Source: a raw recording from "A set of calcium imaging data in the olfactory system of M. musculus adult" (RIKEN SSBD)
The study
In vivo two-photon GCaMP imaging of sensory neurons, their axon terminals in glomeruli, and mitral/tufted cells in adult mice, comparing activity during nasal airflow and during odors at several dilutions.

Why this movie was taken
It is the blank (no odor, inferred from the file name) trial of a concentration series; the sister trials use valeraldehyde (1:900, 1:300, 1:100) and benzaldehyde (1:900). The mouse is tracheotomized, with artificial sniffing, one cycle per 0.6 s (inferred). GCaMP3 (brighter when calcium rises) is in mitral/tufted cells, inferred to be dendrites in glomeruli. Both panels show the same 501 x 24 µm strip, 0.66 µm per pixel, enlarged 3x. Top: fluorescence in gray, fixed contrast. Bottom: dF/F against the mean of 48-53 s, blurred by 4 µm: black no change, red +30%, yellow +80%, white +150% or more, blue -25%, cyan -50%. 198 frames, 0.111 s apart, each the mean of 3 scans, cover 48.0 to 69.8 s of a 73 s recording. No stimulus or breathing trace exists; odor onset in sister trials is inferred at about 55 s. Motion and bleaching are uncorrected, and detector offset is not subtracted.

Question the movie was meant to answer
Without odor, does fluorescence along the strip change over time, and if so where and with what timing?

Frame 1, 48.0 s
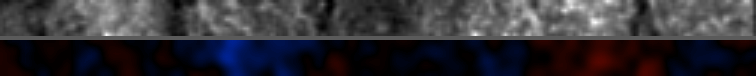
The strip crosses the glomerular layer of the olfactory bulb, where sensory axons carrying one receptor type converge on the apical dendrites of mitral and tufted cells. GCaMP3 in those dendrites brightens when calcium enters during synaptic excitation and spikes. Densely textured dendritic tufts, roughly 100 µm across, are separated by dark gaps, probably periglomerular cell bodies or vessels that lack the indicator. The stretch between the second and last gaps, dim at one end and bright at the other, is about 205 µm long, more than twice the tuft before it, so it probably holds more than one glomerulus.

In other work, many sensory neurons respond to the mechanical push of airflow as well as to odor: about half of glomeruli receive airflow-driven input and some 80% contain airflow-responsive mitral dendrites (PMC13116878). With airflow driven artificially and no odor, this trial asks what activity the network generates by itself or from airflow alone.

At present the tufts are near baseline but not uniform. The tuft between the first two gaps sits about 6% below its 48–53 s mean, while the bright tuft before the last gap sits about 5% above. The glomeruli may already be fluctuating separately, perhaps at different phases of the sniff cycle. One frame cannot separate that from slow drift or tissue movement.

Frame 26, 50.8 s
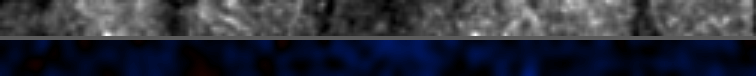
Mitral/tufted dendrites in the long stretch, from the second gap to a sharp internal edge, already load and lose calcium once per inferred sniff. They are high at 48.1, 48.7, 49.3, 50.0 and 50.5 s and low in between, swinging about 10% either side of the mean just before the edge and about 5% nearer the second gap. A 0.6 s rhythm this regular, without odor, fits sensory neurons driven by each pulse of nasal air, passed on to the dendrites.

Other glomeruli add slower, separate changes. The tuft between the first two gaps is low at 48.6 and 49.7 s and about 7% high at 49.2 s, with a weaker high one sniff later at 50.0 s. The tuft between the internal edge and the last gap does nearly the reverse, about 10% high at 48.1–48.2 s, low at 49.0 s and high again at 50.2 s. At 49.7 s the edge separates dendrites 12% low from dendrites near their mean, so a glomerular border probably lies there.

By 50.8 s most of the strip is slightly low together, at a trough of the cycle. Sideways movement stays below 0.2 µm and cannot explain this; rhythmic axial movement remains possible without a breathing trace.

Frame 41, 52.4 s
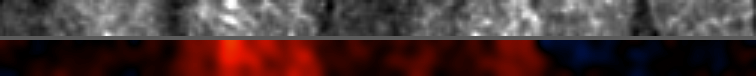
The mitral/tufted dendrites in the tuft between the first two gaps take up calcium together in a burst, the largest rise so far. The tuft lies about 8% below its mean at 51.0–52.0 s, slightly above it by 52.2 s, and about 20% above on average at 52.4 s, with 35–40% in its brightest patch. The change fills the tuft and stops at its borders, which fits neural activity better than movement. In other work, glutamate spillover and electrical synapses within a glomerulus shape and synchronize its cells (PMC5776129); that probably happens here. The dendrites nearest the first gap follow the same time course at lower amplitude, about 15%, perhaps because fewer of them take part.

The long stretch keeps its sniff-length rhythm up to the internal edge, with highs at 51.2, 51.8 and 52.4 s. The burst peaks together with the last of these, about 10% just before the edge, so a sniff probably triggered an unusually strong response in a tuft that had been low for a second. Dendrites beyond the edge stay near or below baseline throughout, further supporting a separate glomerulus there.

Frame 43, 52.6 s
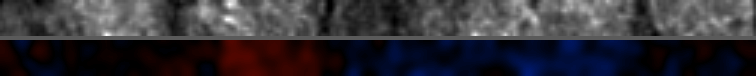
Calcium in the tuft between the first two gaps falls almost as abruptly as it rose. Its dendrites drop from about 20% above their mean at 52.4 s to about 7% by 52.6 s, as excitation stops and calcium is pumped out or buffered. Feedback inhibition from periglomerular cells may help, but the movie cannot show that. A fall to one third in 0.2 s is near the limit of the indicator, whose decay took about 0.22 s in beating heart cells (PMC4630588), so a small axial contribution is possible but not required.

The dendrites nearest the first gap, which rose less, are already near baseline, while the rest stay raised beyond a fairly sharp border in amplitude. Both parts move together in time, so this looks more like uneven participation within one glomerulus than a second glomerulus.

In the long stretch, dendrites before the internal edge slip from mildly raised to 3–4% below their mean, and those beyond it sink to about 5% low. The glomeruli therefore fall together, as expected at the end of a sniff. The tuft after the last gap barely changes, so the decline is not a uniform loss of signal along the strip.

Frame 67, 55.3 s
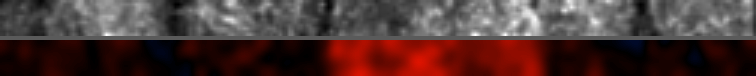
Mitral/tufted dendrites nearest the second gap now fire the strongest burst this zone has shown, on top of the cycle they share with their neighbours. From the second gap to the internal edge calcium peaks at 52.9, 53.6, 54.2, 54.8 and 55.3 s, once per inferred sniff. Earlier peaks reach 3–6% nearer the second gap and up to 12% just before the edge; at 55.3 s they reach about 20% and 16%. The extra drive thus falls mainly on the dim zone nearest the second gap, with a smaller addition up to the edge. Dendrites beyond the edge stay about 3% raised, so excitation is local, and whole-tissue movement is an unlikely cause.

The tuft between the first two gaps bursts again at 52.9 s, about 15%, and weakly at 54.3 s, about 9%, so the fall by 52.6 s was a trough between bursts. It is at baseline by 55.3 s.

The large rise starts at 55.2 s, when the fastest odor responses begin in the sister trials. A pressure or flow change from valve switching could drive mechanosensitive inputs, and a trace of odor left in the line would look the same. Chance cannot be excluded from one trial, but this zone made nothing as large in the preceding seven seconds.

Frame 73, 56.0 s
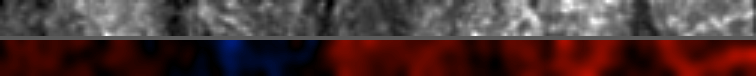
The tuft after the last gap begins a sustained calcium elevation while the shared burst next to it ends. That tuft is slightly raised from 55.4 s and steps up to about 13% above its mean by 56.0 s, level with the tuft between the internal edge and the last gap. In the sister trials the same tuft responds from 55.2–55.3 s and is the most strongly driven by the weakest valeraldehyde, so a trace of odor or a flow change at the switch is a plausible cause here.

The burst ends in two steps. Dendrites just before the internal edge drop to about 2% by 55.5 s and 5% below their mean at 55.6–55.7 s, while those nearer the second gap are still 10% raised at 55.5 s and reach baseline near 55.7 s. The steps meet inside the zone, which favors two co-active glomeruli, roughly 85–90 and 55 µm across.

Both climb again from 55.9 s to about 11% and 7% at 56.0 s, one inferred sniff after the burst. The tuft between the first two gaps instead slips about 3% below its mean. Lateral inhibition could do this, although in other work strong lateral inhibition between glomeruli is sparse (PMC6367436); loss of drive is as likely.

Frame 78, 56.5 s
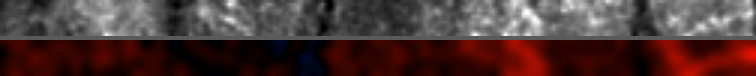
Mitral/tufted dendrites along most of the strip run through one shared calcium cycle, largest just before the internal edge. There calcium falls from about 7% above the mean at 56.0 s to 7% below at 56.3 s and reaches 13% above at 56.5 s. Dendrites nearer the second gap fall from 11% to baseline and recover to 6%, and the tufts beyond the edge and after the last gap dip and rise at the same moments. Common airflow drive explains the shared timing; the different depth and level in each zone, with a step between the two before the edge, supports separate glomeruli. A rhythmic axial movement could mimic the timing.

Lows at 55.6–55.7 and 56.3 s, and highs at 55.3, 56.0 and 56.5 s, continue the spacing of about one inferred sniff present since the start.

The tuft between the first two gaps reaches about 7% below its mean at 56.3 s and returns to baseline by 56.5 s, so its low spell is brief. The tuft after the last gap never returns to baseline, cycling between about 7% and 15% above it. The gain is greatest along one oblique dendrite but spreads across the tuft, which fits sustained calcium better than a focus shift.

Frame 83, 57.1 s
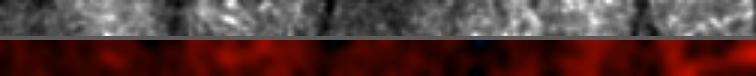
Mitral/tufted dendrites just before the internal edge run through another calcium cycle, in step with the rest of the strip. From about 13% above their mean at 56.5 s they sink to 7% below it at 56.9 s and are about 5% above by 57.1 s. This low again follows the last by about one inferred sniff, in keeping with rhythmic airflow drive.

The other tufts dip at 56.9 s too and recover by 57.1 s. The tuft between the first two gaps, 6–7% raised at 56.6–56.7 s, is back near its mean at 56.9 s and gains most, to about 12%. The tuft between the edge and the last gap goes from 2% to 11%, and the tuft after the last gap from 8% to 13%. A shared dip and rebound fits common airflow drive, but also whole-tissue axial movement. What differs between glomeruli is how strongly each responds and from what level, which airflow acting on differently sensitive receptor types would produce.

The tuft after the last gap now shows both a standing elevation, never below about 7% since 55.9 s, and the sniff-length cycle on top of it.

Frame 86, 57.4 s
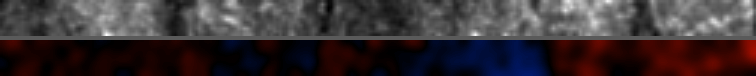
Mitral/tufted dendrites across the strip lose calcium together at the end of the cycle that peaked at 57.1–57.2 s, but from different levels. Between 57.2 and 57.4 s those just before the internal edge go from about 6% above their mean to 6% below it, those nearer the second gap from 10% to baseline, those beyond the edge from 15% to 5%, and those after the last gap from 14% to 8%. The sharp contrast across the edge at 57.4 s, low on one side and raised on the other, is therefore a difference of standing level and not of timing. Separate glomeruli receiving the same airflow pulse, with different excitation and inhibition, would look like this. A shared axial movement could contribute to the common fall but would not set the different levels.

The rebound before this fall was weaker just before the edge than at 56.5 s, so any airflow drive probably varies in strength from cycle to cycle.

The tuft between the first two gaps relaxes to about baseline without a burst like the one at 52.4 s.

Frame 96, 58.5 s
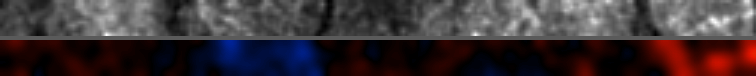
Mitral/tufted dendrites in the tuft after the last gap reach their strongest elevation so far, while calcium stays low in the tuft between the first two gaps. The former average about 21% above their mean at 57.7 s, with more than 25% in their brightest parts, ease to 10% at 58.1 s and return to 18% at 58.3–58.4 s, one inferred sniff later. Sniff-paced input on a standing elevation is the simplest reading. The gain is greatest along the gap margin and oblique dendrite, where a small focus shift would also show, but it fills the tuft, and the neighbouring tuft across the gap is near baseline at 57.6 s. In the weak benzaldehyde sister trial this tuft holds a similar elevation over the same seconds, so something common to both trials, such as altered flow or a trace of odor, may sustain it.

The tuft between the first two gaps is 4–8% low for most of 57.6–58.5 s, outlasting its earlier brief low. Reduced drive or lateral inhibition could explain this.

Dendrites just before the internal edge peak at 57.7 s, dip to 10% low at 58.1 s and recover, and those nearer the second gap follow with a shallower dip. Dendrites beyond the edge rise slightly later, from 57.8 s.

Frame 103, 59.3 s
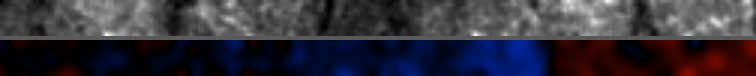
Mitral/tufted dendrites from the second gap to the internal edge pass through two more calcium troughs, about one inferred sniff apart. They sink together at 58.6 s, peak at 59.0 s and sink again at 59.3 s, to about 11% below their mean just before the edge and 5% nearer the second gap. Between troughs, dendrites nearer the second gap rise about 7% above their mean, while those before the edge barely exceed theirs. This fits two glomeruli sharing sniff timing but differing in net excitation.

The tuft after the last gap keeps the same beat, about 9% raised at 58.7 s, 17% at 59.0 s and 7% at 59.3 s. The shared rhythm supports common airflow drive, but rhythmic axial movement could contribute. Dendrites beyond the edge gain about 8% by 59.1 s and stay 3–5% raised while those before the edge are deeply low, so the border again separates two levels.

The tuft between the first two gaps misses the 59.0 s peak altogether, lying about 9% low, and recovers to 3% low by 59.3 s. Its suppression probably lifts gradually, and while it lasts the sniff-timed rise is weak or absent.

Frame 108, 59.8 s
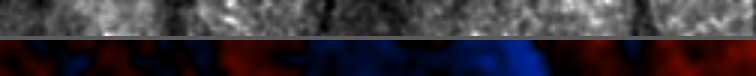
Mitral/tufted dendrites before the internal edge complete another calcium cycle. They leave their 59.3 s trough quickly, reach about 7% above their mean at 59.5 s and are 9% below by 59.8 s. This is their twentieth low since the movie began, and the lows average 0.60 s apart, so this zone has kept the inferred sniff rhythm from the start despite variable peaks. Airflow drive is the simplest explanation.

Other glomeruli join almost in step. Dendrites nearer the second gap peak at about 5% at 59.6 s, those beyond the edge reach 12% and those after the last gap 18% at 59.5–59.6 s, all within one frame of each other, and all then fall. Offsets this small are hardly resolved here; what distinguishes the glomeruli is amplitude and standing level, which differing synaptic drive and inhibition would set. Axial motion may add to the shared part.

The tuft between the first two gaps reaches about 11% at 59.6 s, then declines, staying about 4% raised at 59.8 s. Once its suppression lifts, it joins the cycle.

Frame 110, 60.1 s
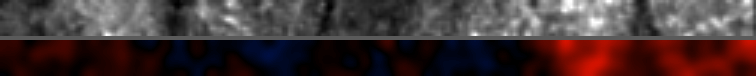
Mitral/tufted dendrites between the internal edge and the last gap, which sat out the 55.3 s burst, now take up calcium strongly themselves. They are about 3% above their mean at 59.8 s, rise to 15% in one frame and reach about 18% by 60.1 s, their largest average rise so far, with 25% or more in the brightest parts. The increase stops sharply at the edge: at 60.0 s, dendrites just before it are still about 6% low. Bright dendrites intensify in place, so local synaptic excitation explains this better than whole-tissue movement, though the abrupt onset leaves room for some axial shift.

This rise comes about one inferred sniff after their last gain, so airflow may have triggered an unusually strong cycle.

Dendrites before the edge recover only to about baseline by 60.1 s, keeping their usual timing with a weaker rebound. The tuft between the first two gaps loses its mild elevation and slips to about its mean. Lateral inhibition could contribute, but its decline began before this burst. The tuft after the last gap stays raised and strengthens modestly.

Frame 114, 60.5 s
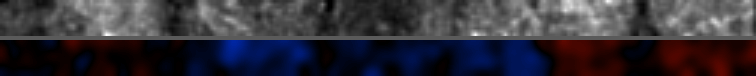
Mitral/tufted dendrites between the internal edge and the last gap hold their calcium burst for about 0.3 s, then lose it quickly. They stay about 18% above their mean through 60.3 s, drop to 11% by 60.4 s and are only 5% raised by 60.5 s, as excitation probably stops and calcium is cleared.

Other glomeruli fall at the same step. Dendrites before the edge rise only about 6% at 60.2 s, then sink 6–7% below their mean by 60.4–60.5 s, again about one inferred sniff after their last low. The tuft between the first two gaps drops to about 7% low, and the tuft after the last gap halves but stays raised. A fall shared by neighbours fits the end of a common airflow pulse, perhaps with inhibition, but equally some axial movement.

Movement cannot easily explain the differing starting levels: the edge still separates raised from suppressed dendrites. At 60.3 s those nearer the second gap are still about 4% raised while their partner is near baseline, favouring two glomeruli.

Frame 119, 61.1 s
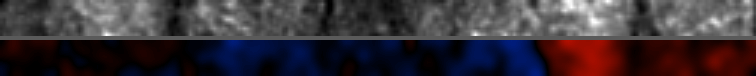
Mitral/tufted dendrites between the internal edge and the last gap fire a second, stronger calcium burst about one inferred sniff after the first. Raised about 10% at 60.6 s, they jump to 27% above their mean at 60.7 s, with nearly 40% in the brightest parts, hold at 60.8 s and ease to about 15% by 61.1 s. Recurrence at sniff spacing makes airflow a likelier trigger, with recruitment within the glomerulus probably enlarging the response. They remain well above baseline when their neighbours reach their trough, so calcium from one sniff probably carries over to the next.

Dendrites before the edge gain about 9% at 60.7 s and are 7% low by 61.1 s, keeping their rhythm. Because they rise alongside the burst, it does not suppress them at once; their later dip may reflect inhibition or simply lost drive.

The tuft between the first two gaps is still about 8% low at 60.6 s, recovers only to near baseline, then sinks. The tuft after the last gap rises with the burst to 15% and falls to 7%.

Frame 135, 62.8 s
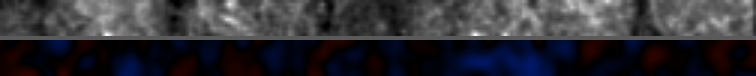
Mitral/tufted dendrites between the internal edge and the last gap keep their calcium raised for nearly two seconds after the 60.7 s burst, then lose it. They climb back to 23% above their mean at 61.2 s, hold about 15–18% to 61.6 s, dip to 8% at 61.8 s, rise again to 19% at 62.1–62.2 s and reach baseline by 62.8 s. Repeated excitation, probably paced by the sniff, renews the calcium until drive fails or inhibition wins.

Dendrites just before the edge keep cycling, with lows at 61.1, 61.7, 62.2–62.3 and 62.8 s and a strong rebound of about 13% at 62.5 s. Most of the strip brightens between these lows, as common airflow drive or axial movement would predict. At 61.6 s, however, the sustained tuft holds at 18% while its neighbour sinks to 6% low, which movement alone explains poorly.

The tuft between the first two gaps leaves its low state with a burst of about 13% at 62.1 s and a smaller rise at 62.6 s. The long elevation after the last gap dwindles from about 7% at 61.3 s to near baseline by 62.8 s. In the benzaldehyde sister trial it fades at nearly the same time, as odor responses end, which suggests that both elevations were tied to the delivery period.

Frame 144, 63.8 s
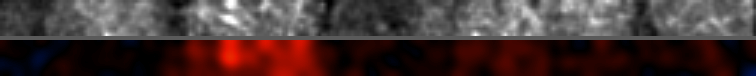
Mitral/tufted dendrites in the tuft between the first two gaps fire two calcium bursts about one inferred sniff apart, the second stronger. They rise from baseline at 62.8 s to about 13% above their mean by 63.3 s, fall to 3% at 63.5 s, then reach about 20% by 63.8 s, matching the 52.4 s peak. Airflow may thus pace this tuft whenever it is excitable, with recruitment within the glomerulus probably enlarging the second response. The dendrites nearest the first gap again rise less, about 11%, with the same timing.

Dendrites before the internal edge keep their rhythm, peaking near 63.2 s and, just before the edge, dipping about 9% below their mean at 63.5 s, along with those nearer the second gap. Each burst peaks roughly one frame after these dendrites do, so the same sniffs probably drive both. The shared, rapid dip could include axial movement, but movement alone does not explain the bursting tuft still gaining at 63.3 and 63.8 s while these dendrites decline. Beyond the edge, the long burst does not resume.

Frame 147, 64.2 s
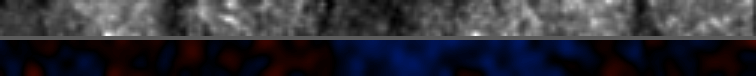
Mitral/tufted dendrites in the tuft between the first two gaps end their second burst in steps: about 20% above their mean at 63.8 s, 16% at 63.9 s, 9% at 64.0 s and near baseline by 64.2 s. Excitation has probably stopped and calcium is being cleared, at about the pace GCaMP3 allows. This decline is more graded than the one at 52.6 s. The dendrites nearest the first gap rose about half as far and fall in proportion, so they share the time course of the rest.

Dendrites from the second gap to the internal edge switch from mildly raised to slightly low by 63.9 s, while their neighbour is still bursting, so shared axial movement alone is a poor explanation. Those just before the edge are lowest at 64.0 s, about 9% down and one inferred sniff after their last low, and partly recover by 64.2 s. Those nearer the second gap stay about 5% low, again favouring two glomeruli. Lateral inhibition from the bursting tuft could deepen this dip, but similar dips occur without such a burst.

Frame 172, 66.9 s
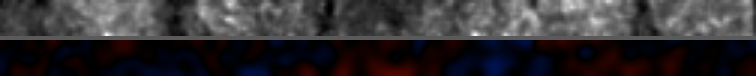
Mitral/tufted dendrites from the second gap to the internal edge keep cycling once per inferred sniff, ending with one of their deepest troughs. Just before the edge calcium peaks at 64.4, 64.9, 65.5, 66.1 and 66.7 s, 6–10% above the mean, and is low at 64.6, 65.3, 65.8 and 66.5 s. At the 66.5 s low it is about 10% down, and dendrites nearer the second gap are 8% down, while those beyond the edge are near baseline and the border is sharp. Differing excitation and inhibition explain that boundary better than axial movement, which may still deepen a shared fall.

Dendrites beyond the edge carry a mild elevation of their own, 7–9% at 65.7–66.0 s, that is gone by 66.5 s. By 66.9 s dendrites nearer the second gap are about 3% raised while those before the edge are 3% low, a small difference that again favours two glomeruli.

The tuft between the first two gaps makes one more, weaker rise of about 8% at 64.4 s, a sniff after its pair of bursts, then swings within about 6% of its mean. The bursting therefore fades over successive sniffs.

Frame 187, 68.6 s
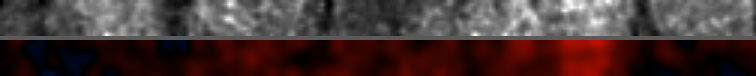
Mitral/tufted dendrites between the internal edge and the last gap build calcium over about a second and burst again. About 3% below their mean at 67.3 s, they are 5–6% above it by 67.5–67.7 s and 11% at 67.8 s, stay mildly raised, then jump from 5% to about 15% at 68.5–68.6 s. A jump from an already raised level suggests that renewed excitation adds to calcium not yet cleared.

Most of the strip from the first gap to the edge instead swings about its mean: low at 67.7 s, high at 67.9–68.0 s, low again at 68.3 s and high at 68.6 s, by 6–11% before the edge. Repeats near 0.6 s fit airflow pacing. The tuft between the first two gaps joins in weakly, reaching 4–6%, so its sniff-timed drive can persist without bursting.

Such synchrony also fits axial movement, but tissue before the first gap and after the last changes by 3% or less, and at 67.7 s dendrites just before the edge are 7% low while those beyond it are 6% raised. At 67.3 s dendrites just before the edge are mildly raised while those nearer the second gap are slightly low, again favouring two glomeruli.

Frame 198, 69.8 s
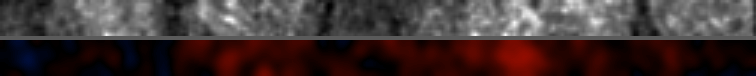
Mitral/tufted dendrites across much of the strip run through two more cycles of calcium loss and gain, and highs near 68.6, 69.1 and 69.7–69.8 s match the inferred 0.6 s sniff. From the first gap to the internal edge they swing from mildly raised to low by 68.8–68.9 s, about 6% down just before the edge. Dendrites beyond the edge lose nearly all of their 15% burst by 68.9 s and regain 13% at 69.1 s. Local circuits probably set how far each glomerulus moves, though axial movement may add to a shared change.

The 69.1 s cycle is unusually strong: dendrites just before the edge reach about 17%, as high as at any time, and the tuft between the first two gaps bursts to about 15% at 69.1–69.2 s before returning to baseline by 69.6 s. Its first-gap side rises and falls with the rest, so it behaves as one glomerulus.

At 69.6 s dendrites nearer the second gap are slightly low while their partner is already 6% raised, again favouring two glomeruli. By 69.8 s the partner reaches 12% while dendrites beyond the edge are down to 4%. Without odor, local, sniff-paced fluctuation thus persists to the end, with airflow its likeliest but unproven driver.

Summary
Airflow-sensitive sensory neurons probably excite mitral/tufted dendrites in glomeruli, where coupling and local inhibition shape the calcium that GCaMP3 reports. Dendrites from the second gap to the internal edge cycled every 0.60 s from the first frame to the last, 36 lows in all, usually by about 10% just before the edge and 5% nearer the second gap. The other glomeruli followed the same beat more weakly, nearly in phase, and added slower changes of their own. The tuft between the first two gaps burst at 52.4 s (about 20%) and 52.9 s, stayed mostly low at 57.6–59.3 s and around 60.5 s, then burst at 62.1, 63.3, 63.8 and 69.2 s. Dendrites nearest the second gap made their largest rise, about 20%, at 55.3 s. The tuft after the last gap held a sniff-modulated elevation from 55.4–55.9 s until about 62–63 s, with peaks near 20%. Dendrites beyond the edge burst at 60.1 and 60.7 s (27%), stayed raised until about 62.5 s, and rose again at 68.6 s.

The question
Yes. Fluorescence changes without odor, in three patterns. First, a 0.6 s rhythm runs throughout and is strongest before the internal edge; the same rate appears in all five trials of the series. Second, single glomeruli burst irregularly in size, mostly near the peaks of that rhythm. Third, some changes coincide with the sister trials' odor period: the 55.3 s burst falls within about a frame of their earliest onsets, and the tuft after the last gap stays raised for the same seconds and by nearly the same amount as with weak benzaldehyde. This blank may therefore not be free of stimulation; a flow change at the valve or trace odor could explain it. Average changes of about 5–27% (more in small patches) respect glomerular borders. Sideways movement is below 0.2 µm, and each cycling zone brightens almost uniformly in proportion, so movement is unlikely to explain most of it. Without a breathing trace, focus control or repeats, airflow, intrinsic activity and some axial movement cannot be fully separated.

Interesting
1. Neighbouring glomeruli share a beat but weight it differently: it accounts for most of the change before the internal edge, while the tuft between the first two gaps is dominated by bursts of varying size. In other work airflow responsiveness also differs between glomeruli (PMC13116878). The difference is secure, its cause uncertain. Changing the sniff rate or stopping airflow while recording breathing and a calcium-insensitive marker would test it.

2. The tuft after the last gap, strongly driven by valeraldehyde even at 1:900, was raised in this blank during the delivery period. Trace odor, altered flow or a coincidence could each explain it. The timing is secure, the cause open. Repeated blanks with a fresh line, and trials without valve switching, would decide.

3. Dendrites beyond the edge stayed raised for nearly two seconds after 60.7 s, and some bursts came in pairs with the second stronger (60.1/60.7 and 63.3/63.8 s), although the 52.4/52.9 s pair weakened. Excitation may summate across sniffs. Confidence is moderate for the pattern, low for the mechanism. Imaging sensory terminals at the same time, or blocking glutamate receptors or gap junctions, could separate input from local recruitment.

